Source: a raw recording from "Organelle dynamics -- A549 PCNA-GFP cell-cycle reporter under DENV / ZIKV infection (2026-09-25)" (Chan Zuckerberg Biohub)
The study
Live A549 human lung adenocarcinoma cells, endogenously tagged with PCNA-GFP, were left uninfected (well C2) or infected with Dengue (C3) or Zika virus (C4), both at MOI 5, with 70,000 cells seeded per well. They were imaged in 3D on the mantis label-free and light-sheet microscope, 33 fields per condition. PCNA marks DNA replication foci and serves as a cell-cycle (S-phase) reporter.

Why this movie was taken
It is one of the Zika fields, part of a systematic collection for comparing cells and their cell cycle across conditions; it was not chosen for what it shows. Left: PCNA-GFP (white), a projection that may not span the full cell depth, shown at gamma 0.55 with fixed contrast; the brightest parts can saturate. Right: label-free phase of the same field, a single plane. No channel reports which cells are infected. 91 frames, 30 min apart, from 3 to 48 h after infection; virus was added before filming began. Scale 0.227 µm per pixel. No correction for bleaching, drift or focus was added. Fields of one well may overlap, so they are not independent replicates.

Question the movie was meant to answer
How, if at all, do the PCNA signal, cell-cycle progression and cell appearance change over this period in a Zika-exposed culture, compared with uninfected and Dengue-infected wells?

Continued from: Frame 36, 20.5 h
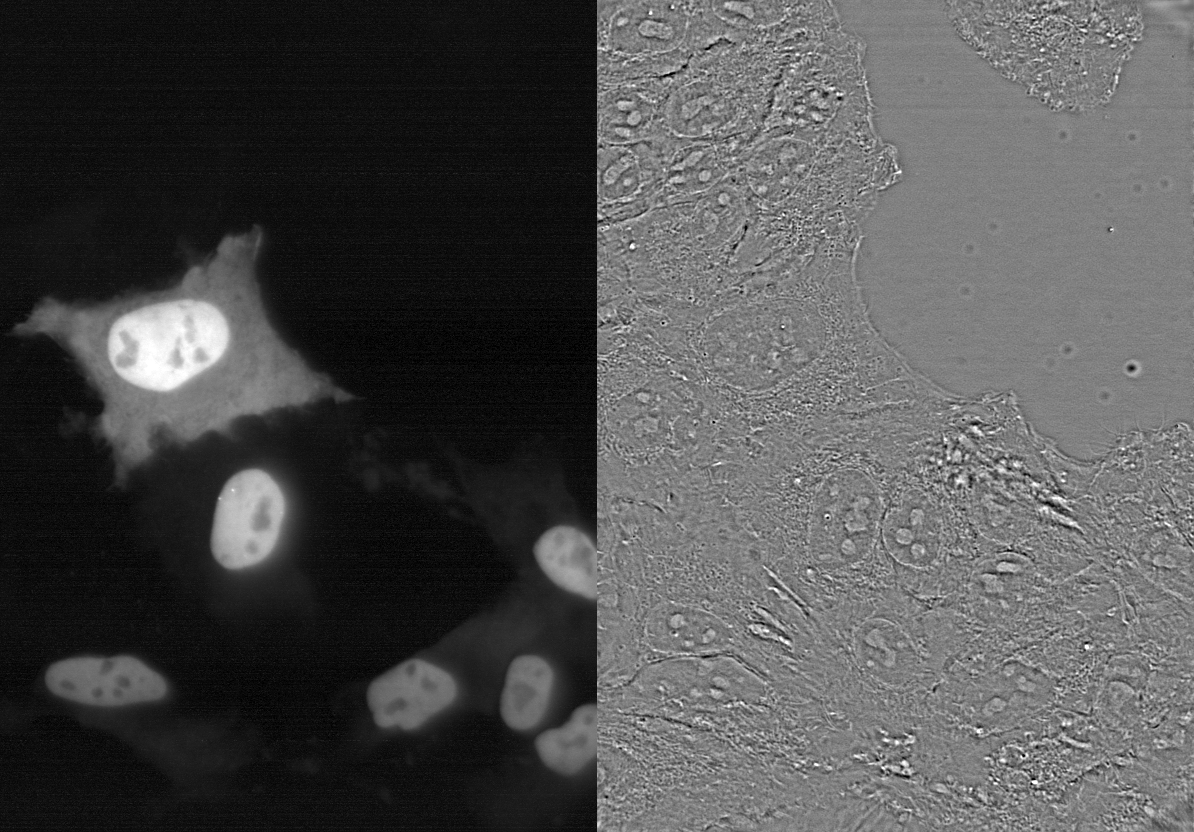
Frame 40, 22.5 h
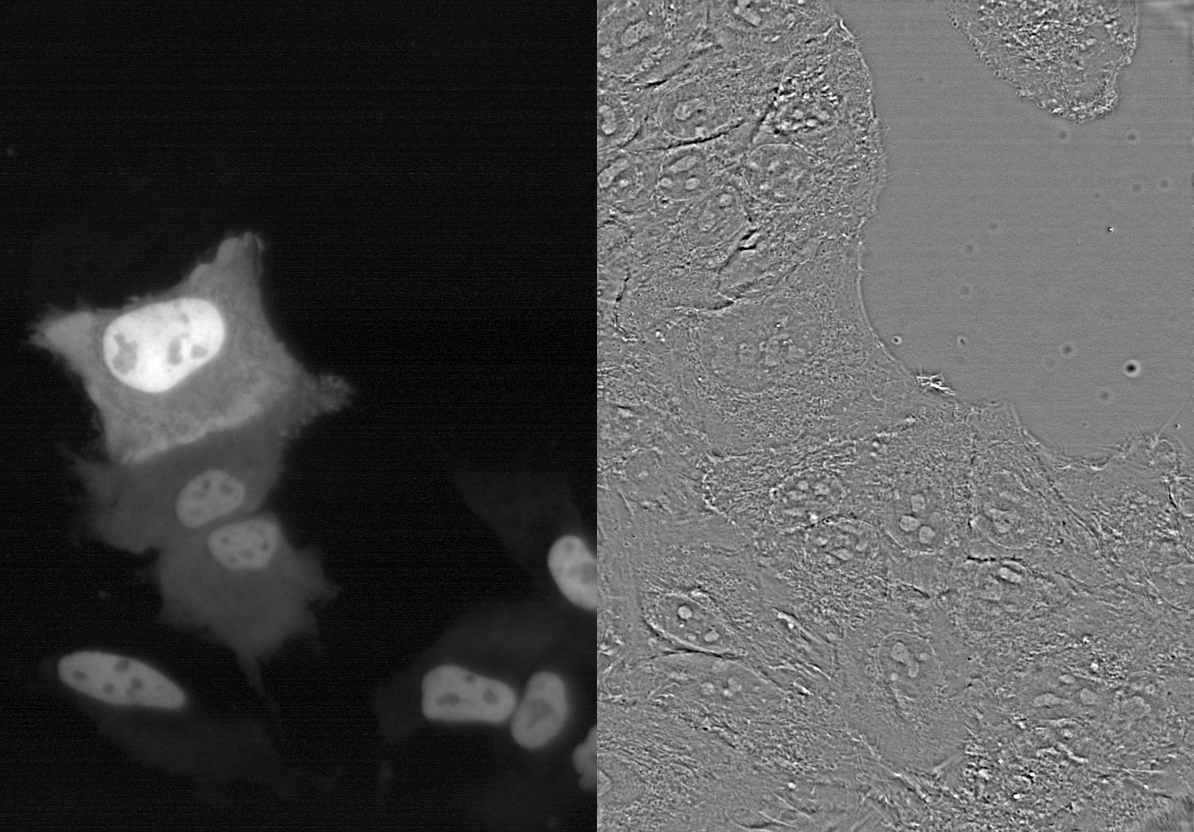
The central labelled cell completes mitosis, confirming that its loss of PCNA foci marked S-phase exit. Its last rim puncta are gone by 21.0 h, with the nucleus still intact. By 21.5 h the cell is elongated, held by retraction fibres, with dim PCNA throughout and two separated darker patches, most likely the anaphase chromosome sets excluding PCNA. Envelope breakdown and chromosome separation thus fit within about half an hour, arguing against a prolonged spindle-checkpoint delay.

By 22.0 h PCNA is re-accumulating in two daughter nuclei as import resumes. At 22.5 h the nuclei stand out further, with dark nucleoli and no foci, consistent with early G1, while the daughters spread and separate. G2 was short, no more than about 1.5 h after most foci vanished, so 18.5 h of culture after filming began, in a Zika-exposed well, did not prevent this cell from passing G2 and mitosis.

The other labelled nuclei remain without foci, including the older daughters about 14 h after division. The uppermost cell has still not divided, about 12 h after its nucleus became smooth; the replicating neighbours divided within about 2 h of losing their foci. No death is visible, and infection remains unidentified.

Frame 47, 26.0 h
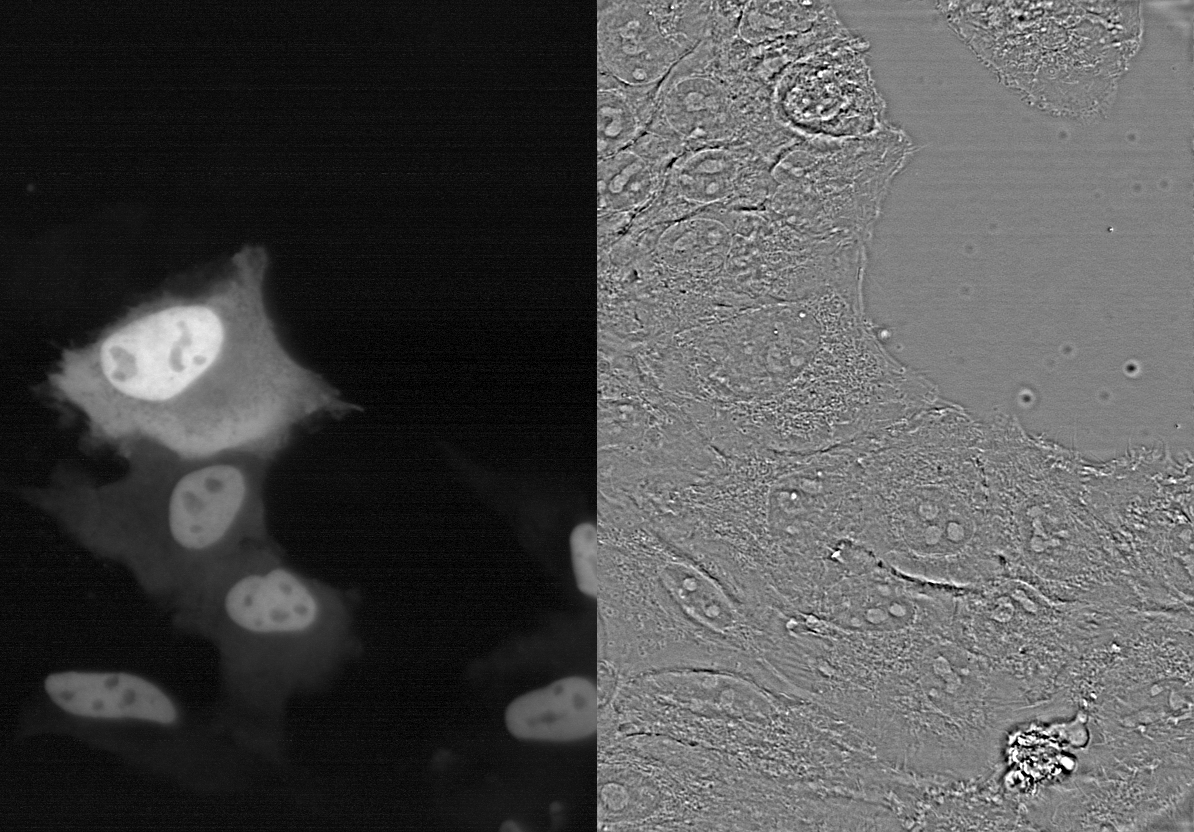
A vesicle-rich, unlabelled cell low in the sheet probably begins to die, the first such candidate here. Its granular cytoplasm draws into a raised, blebbing body by 25.5 h, then shrinks into an irregular, clumped mass with attached vesicles by 26.0 h, resembling apoptosis. Abnormal division is not excluded; failure to respread would settle it. Zika can kill cells, but one unidentified cell cannot be attributed to virus. By contrast, an upper-sheet cell is smoothly round on retraction fibres at 24.0 h and flat again by 25.0 h, as in normal mitosis. A granular cell at the sheet's edge stays partly raised from about 23.5 h, far longer than a mitosis here, perhaps stressed.

The newest labelled daughters remain in G1-like state: their nuclei enlarge and move apart, with smooth PCNA and no foci, one still lobed. The older labelled nuclei also lack foci, including the remaining right-hand ones as they shift toward the field's edge. The uppermost cell still has not divided; its nucleus is no longer saturated and is smooth around large nucleoli, so the absence of foci is real and a prolonged G2-like or arrested state is plausible.

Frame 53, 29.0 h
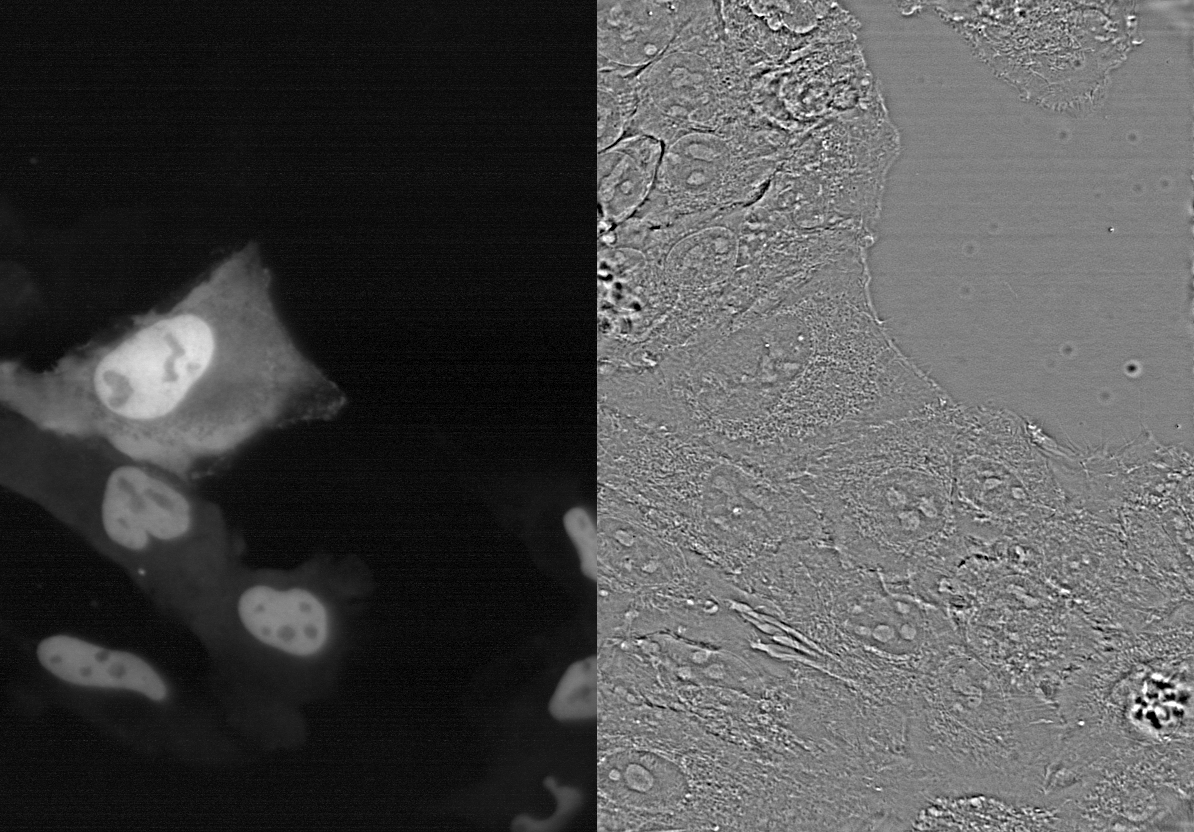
The cell suspected of dying has almost certainly died: its remains stay a compact, coarsely granular ball for 3 h and never respread, unlike the mitotic cells here, which recover within about an hour. The ball drifts away from where the cell stood, so its attachment is probably failing. A similar granular body appears at the left edge by 28.5-29.0 h, perhaps a second dying cell or debris carried in. Neither death can be assigned to Zika. The granular cell at the sheet's edge stays raised and coarse through 29.0 h, more than 5 h after it lifted, so it has neither completed a mitosis nor recovered.

Cells still appear to divide: an unlabelled one near the free margin is raised and polygonal at 27.0 h and flat again by 27.5 h, though I cannot pair its daughters.

The upper of the newest labelled daughters folds its nucleus into a deeply cleft shape as it moves alongside the uppermost cell, probably under mechanical compression. Its PCNA stays smooth, so this is neither S-phase entry nor mitosis. The other labelled nuclei also lack foci, and a dim, horseshoe-shaped one that enters at the lower-right corner from 26.5 h shows none either. The uppermost cell extends a broad protrusion from 28.0 h, so it is motile but undivided.

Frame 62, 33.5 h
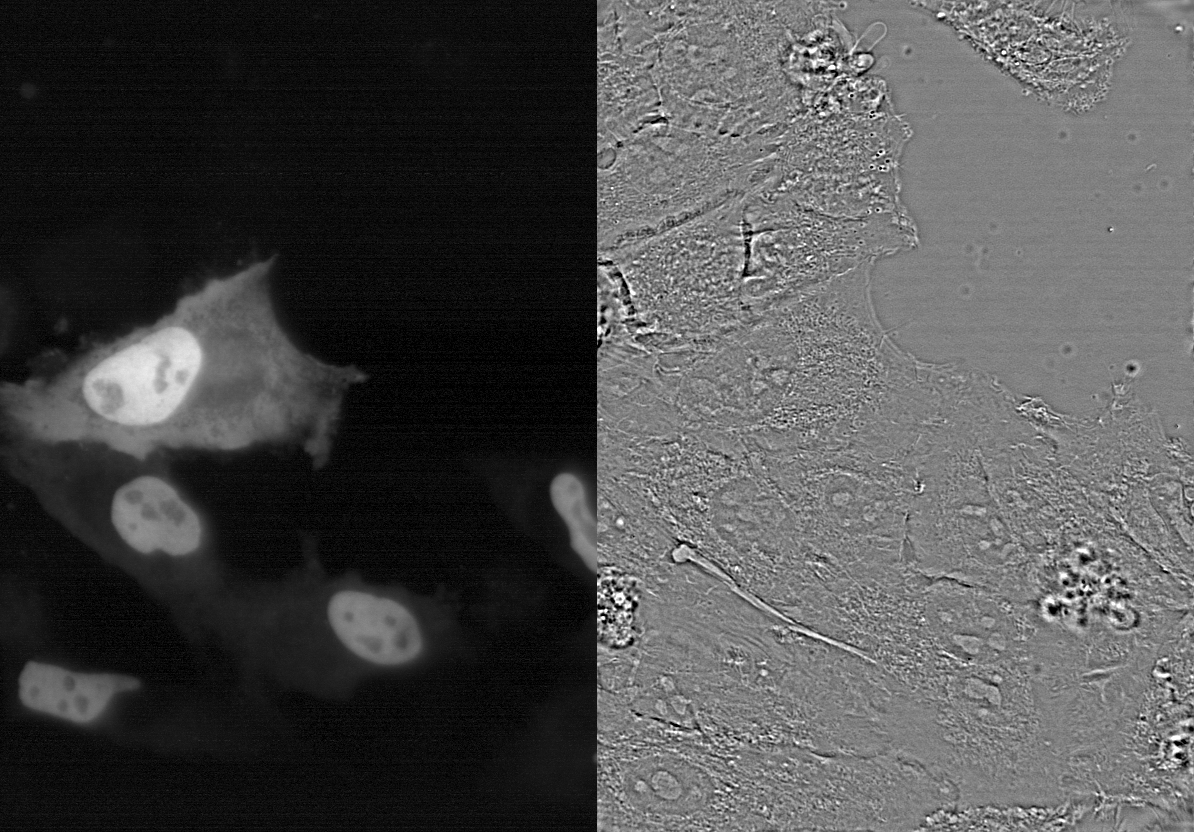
Cell death in this sheet is becoming recurrent. A spread, unlabelled cell in the lower sheet collapses into a tight cluster of vesicles by 29.5 h. It never respreads and loosens into separate blebs by 33.5 h, resembling apoptosis with late fragmentation. The granular cell at the sheet's edge, raised since about 23.5 h, contracts and blebs by 32.5 h, a probable further death after a long prelude, though still too recent to confirm. Another clumped body appears at the left edge by 32.0 h, of unknown origin. Late Zika cytopathic effect fits the timing; uninfected fields filmed on the same schedule show no such collapsed bodies by now, so light stress alone is a weaker explanation.

Division probably continues: an unlabelled mid-sheet cell raises its borders on retraction fibres at 30.5 h and is flat by 31.0 h, though I cannot pair daughters.

The cleft labelled daughter nucleus reopens into a notched oval, supporting reversible deformation. Both newest daughters remain without foci 11.5 h after division, as does the lower-left nucleus, about 18 h after its division. Many uninfected daughters restart within 4-10 h, although one pair stays foci-free far longer, so G1 here is probably long or arrested without being unique to this well. The uppermost cell ruffles but remains undivided.

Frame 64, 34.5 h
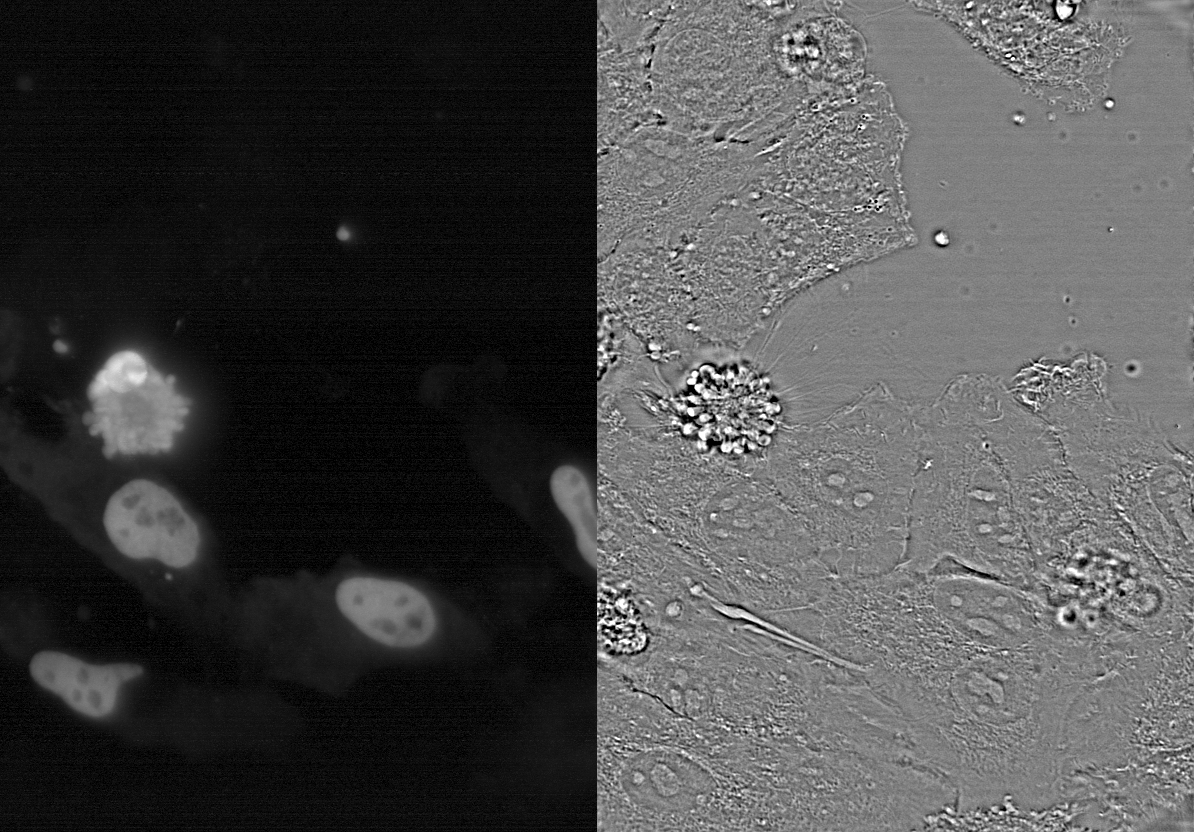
The uppermost labelled cell most likely begins to die, abruptly. At 34.0 h it is still spread, with an intact PCNA-filled nucleus; by 34.5 h it has contracted to a small body covered in short blebs, leaving retraction fibres and bare substrate where it lay. Its PCNA stays bright, densest in a lump at one side, probably the remains of the nucleus. Earlier mitoses instead showed dim PCNA mixing throughout, so actomyosin-driven apoptotic contraction fits better, but failure to respread must confirm it. A PCNA-channel spot over the open substrate coincides with a phase-bright droplet, possibly a shed fragment. This cell was never seen dividing, and its unusually strong PCNA makes it atypical; virus, light stress or prior damage could be responsible.

The contracted cell near the upper margin still has not respread, supporting death. Yet an upper-sheet cell rounds on retraction fibres at 34.0 h and is flat by 34.5 h, probably dividing. The other labelled nuclei remain without foci.

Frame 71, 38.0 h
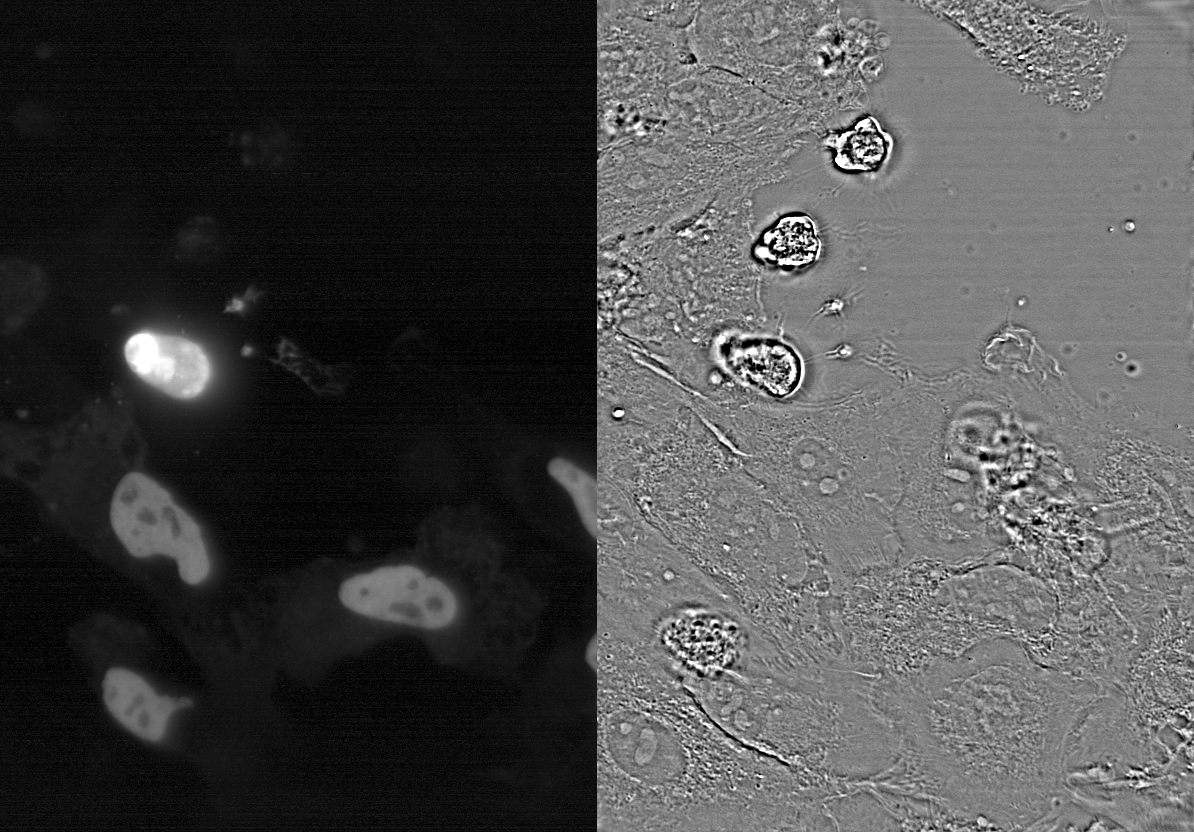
The uppermost labelled cell has died: it blebs violently and sheds PCNA-bright lobes at 35.0 h, condenses into a two-lobed body by 35.5 h, and has not respread by 38.0 h. It leaves PCNA-containing fibre remnants on the substrate. Because the body keeps its bright PCNA, its membrane has probably not yet lysed, favouring apoptosis over primary necrosis.

Death also reaches the free margin. Two neighbouring, previously spread granular cells contract and bleb by 36.0 h, then persist as compact balls while the sheet edge retracts. Their faint signal in the PCNA channel could be weak tag concentrated by shrinkage, or autofluorescence. A further mid-sheet cell probably follows by 36.5 h: a second granular body on retraction fibres appears beside the earlier corpse and stays collapsed to 38.0 h. Death is therefore not confined to the margin. Late Zika cytopathic effect would fit, and uninfected fields under the same illumination keep intact sheets at this time, which argues against light stress alone. Division may continue: an upper-sheet cell is smoothly raised at 35.0 h and flat by 35.5 h.

The surviving labelled nuclei lack foci, now about 16 h after division for the newest daughters. One stretches into a tailed shape, probably through mechanical strain.

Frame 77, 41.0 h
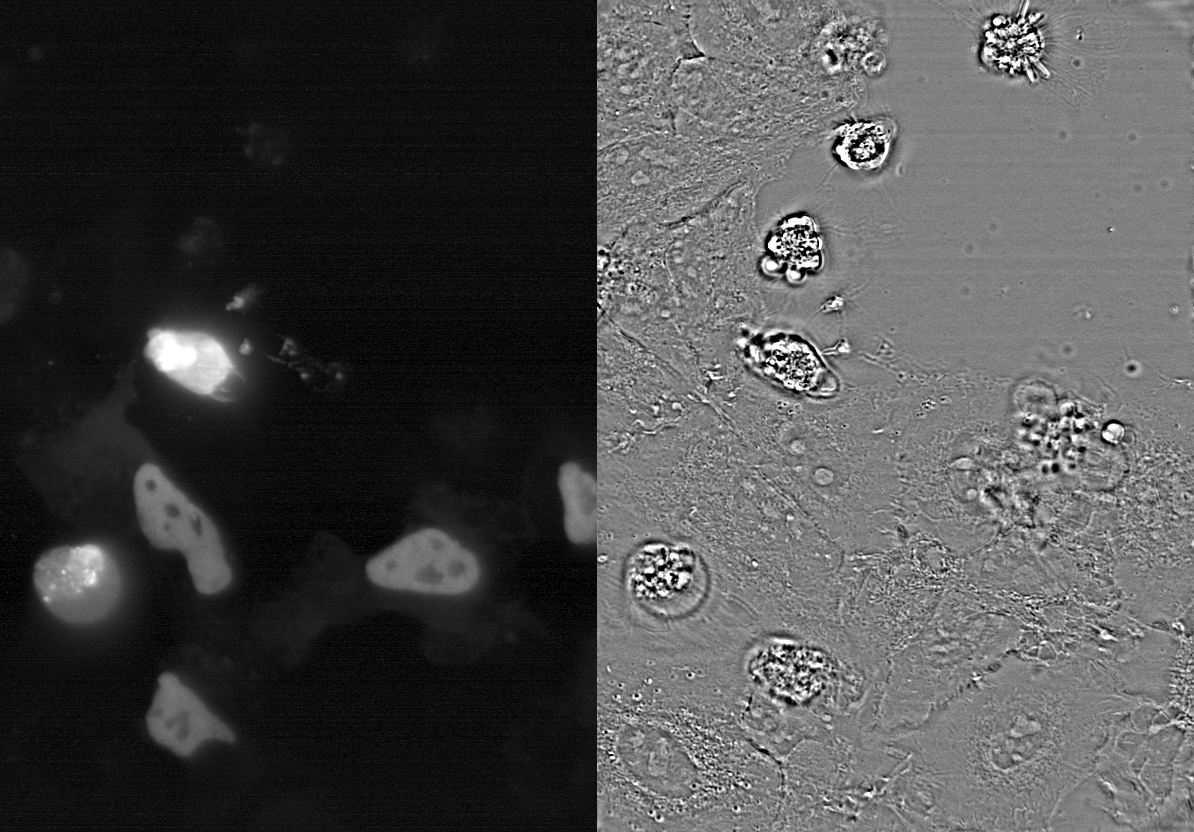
Another free-margin cell probably begins to die: the spread cell at the top, alone on open substrate, is flat through 40.0 h, collapses to a granular ball by 40.5 h, and still stands on thin retraction fibres at 41.0 h. Failure to respread must confirm it. By contrast, a lower-sheet cell draws in sharply on retraction fibres at 39.0 h and is flat by 39.5 h, so not every contraction is lethal; whether it divided is unclear.

The dead uppermost cell keeps its bright PCNA 6.5 h after contracting, so its proteins have not leaked out wholesale, while its substrate remnants break into beads. Dead material near mid-sheet inflates thin-walled blisters from about 38.5-39.0 h, suggesting that membranes are failing as in secondary necrosis.

A round PCNA-channel-bright body appears beside the left-hand nucleus by 41.0 h, where no labelled nucleus stood before. It is probably a detached, dying cell that drifted in. Its bright clumps coincide with granular debris, so they are not evidence of replication.

Attached labelled nuclei change shape but stay smooth and without foci, about 19 h after division for the newest daughters. Their G1 is prolonged or arrested; neither cause nor infection is identified.

